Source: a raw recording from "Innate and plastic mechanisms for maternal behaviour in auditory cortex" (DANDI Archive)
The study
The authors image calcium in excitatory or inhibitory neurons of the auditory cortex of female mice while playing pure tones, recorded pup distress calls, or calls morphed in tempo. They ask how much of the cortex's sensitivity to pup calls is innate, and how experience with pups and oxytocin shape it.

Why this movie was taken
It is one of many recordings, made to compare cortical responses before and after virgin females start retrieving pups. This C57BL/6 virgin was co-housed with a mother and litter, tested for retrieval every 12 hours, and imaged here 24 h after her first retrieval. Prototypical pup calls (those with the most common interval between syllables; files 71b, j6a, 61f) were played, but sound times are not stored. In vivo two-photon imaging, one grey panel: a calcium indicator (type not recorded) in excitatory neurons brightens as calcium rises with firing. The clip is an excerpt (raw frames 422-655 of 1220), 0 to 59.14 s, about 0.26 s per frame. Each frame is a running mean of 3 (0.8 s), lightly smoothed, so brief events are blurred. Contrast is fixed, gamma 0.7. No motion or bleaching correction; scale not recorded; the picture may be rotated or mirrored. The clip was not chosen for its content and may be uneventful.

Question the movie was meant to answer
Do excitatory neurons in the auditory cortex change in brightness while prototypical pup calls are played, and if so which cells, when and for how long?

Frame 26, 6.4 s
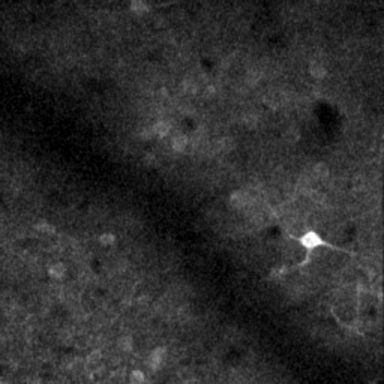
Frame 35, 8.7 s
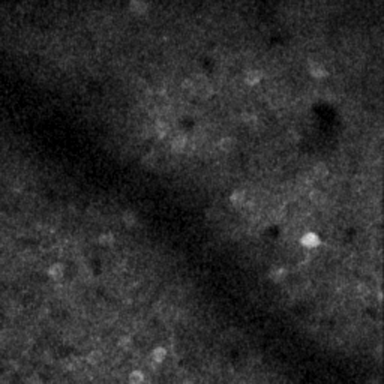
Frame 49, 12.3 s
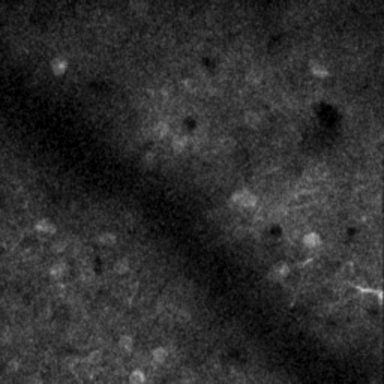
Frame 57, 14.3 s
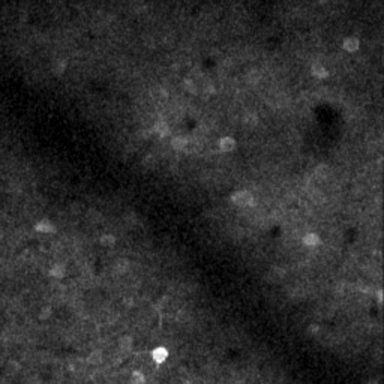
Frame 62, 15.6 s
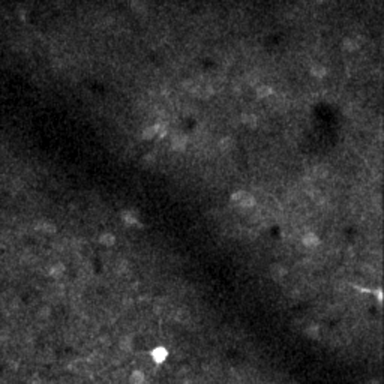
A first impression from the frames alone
Possible 10 s spacing in firing: bursts near 6.4, 16.4, 26.4, 36.6, 46 and 56 s. Seen in frames: a ring-shaped soma at one position lights near 16.4, 26.4, 36.6 and 55.8 s (also at 13.1 s and again near 28 s). The contact sheets suggest this is one cell, although the notes only linked 26.4 with 56.1 s. The strongest event near 6.4 s is the vessel-hole neuron, and near 46 s there is the field-wide neuropil rise, so some strong event falls close to each multiple of about 10 s. Inference: this would fit a regular playback trial, with different cells answering different trials, or a slow internal rhythm. It was found after the fact among many bursts, and clear bursts at 13, 18, 24.6 and 28 s are off the grid, so chance is a serious alternative. It matters because it could recover the missing sound times.

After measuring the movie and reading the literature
Apparent ten-second firing rhythm is not above chance
Brain cells in this mouse do light up near six roughly evenly spaced moments, but they light up so often at other times that a ten-second rhythm is not shown in this one-minute clip, although a weak one cannot be ruled out.

The decisive checks, the full 1220 frames and the protocol interval, could not be run; the folded-peak test on this clip came out against a 10 s rhythm (window p=0.21 to 0.28).

The bursts themselves are real. A ring-shaped excitatory neuron lights repeatedly at one place: strongly near 26.4, 28.3 and 55.8 s, weakly near 13.1, 16.4 and 36.6 s. A neuron with visible dendrites fires near 6.4 s, and five spots start together at 45.3-45.8 s with a field-wide rise.

The spacing is not established. The ring cell is silent at 2 of 6 grid points and fires off the grid at 28.2 s. Of 94 onsets in 20 active spots, 24 fall within a second of the reader's grid and 19.1 would by chance (p=0.21). Random onsets almost always allow some 10 s grid to fit as well. An early analysis gave tiny p values at nearly all periods because it destroyed the true synchrony among cells; it was discarded.

The same measurement finds a schedule where one is plain. In this mouse, before first retrieval and with tones playing, activity recurs every 20 frames, 5.12 s (family p 0.003 or less). This probably marks the tone interval, an inference, and small image shifts share the period, so some may be movement. A drive that strong every 20 frames would have been caught 94% of the time in the main clip; it was not there (p=0.34).

Several results go against my reading. The 40-frame fold is p=0.046 to 0.26 over 27 settings, with consistent phase in both halves. A naive mouse hearing morphed calls has a borderline 10.5 s fold (family p=0.047, uncorrected for six movies), mostly from two slow swells. Power is poor: six cycles detect 3 SD responses 91% of the time but 1.5 SD only 20%. Against a shared rhythm, 3 of 3 unmorphed pup-call clips, one from this mouse, lack it.

Averaging three frames does not create a 10 s peak (6.7% false positives), but the short excerpt makes post-hoc combs easy to find. What caused any burst is untested.

The source paper could not be opened. The nearest paper I opened, PMC12685297, already describes different ensembles answering repeats of one sound; nothing new is left here. My reading, about 78% likely, is a chance pattern in dense, irregular bursting. A weak 10.24 s schedule remains possible, about 14%, and would reveal a protocol setting rather than biology.

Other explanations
1. Calls on a schedule near 40 frames (10.24 s), answered by different cells on different trials. About 14%. For: points listed as 'against' above; the tone movie suggests that frame-multiple timing was used at least once; 1220 and 2020 both equal 20 plus a multiple of 40, arithmetic that could be coincidence. Against: window p=0.21-0.28; the sister clip lacks it.
2. Calls every 20 frames (5.12 s), as in the tone movie, driving the field as strongly. About 4%: p=0.34, with 94% power for tone-sized events (1.6 SD); for 1 SD events power is only 49%, so weak drive stays open.
3. Slow internal rhythm near 10 s. About 3%: same negative fold; nothing here separates it from rival 1.
4. Motion, focus or averaging created the bursts or spacing. About 1%: single somata and dendrites brighten alone; motion correlation 0.18; random events passed through the same 3-frame mean gave the window test a 6.7% false-positive rate, so averaging does not create a 10 s peak.

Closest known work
Nearest opened: PMC12685297 (passages). Same: repeated identical sounds recruit differing auditory-cortex ensembles in two-photon imaging. Differs: known sound times at random 5.8-6.5 s intervals, tones, holographic stimulation. Nothing is left as new: the 10 s spacing is not established.
PMC2214813 (passages opened): awake rat auditory cortex, under 5% of neurons strongly driven at an instant; electrical recording with known sounds.
PMC8387235 (passages opened): pup-call playback in co-housed virgins, tones at 0.5-1 Hz; electrodes and photometry, no matching two-photon interval in the passages read.
PMC13321355 (passages opened): cites the source paper as Schiavo 2020; no imaging interval in the passages read.
PMC7677212 (source): could not be opened.

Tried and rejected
Block-shifted tile null: rejected because nearly every period passed in every movie; it destroyed the real synchrony among cells. Replaced by shuffling whole population events and inter-onset intervals. 2.56 s (10 frames): p=0.20 main, 0.04 sister clip, different phases, dropped. 8.2 s (32 frames) in NV21: p below 0.001 singly, family p 0.07-0.13, amplitude falls from 0.20 to 0.01 between halves, p=0.91 in the main clip, dropped. Tone movie: the 5.12 s period appears in every region tested, including the darkest tiles, and small image shifts carry it (p=0.002, correlation 0.35), so neural activity, scattered light and sound-evoked movement are not separated. The 20 spots were chosen for large brightness changes, so onset counts describe active spots, not all neurons.

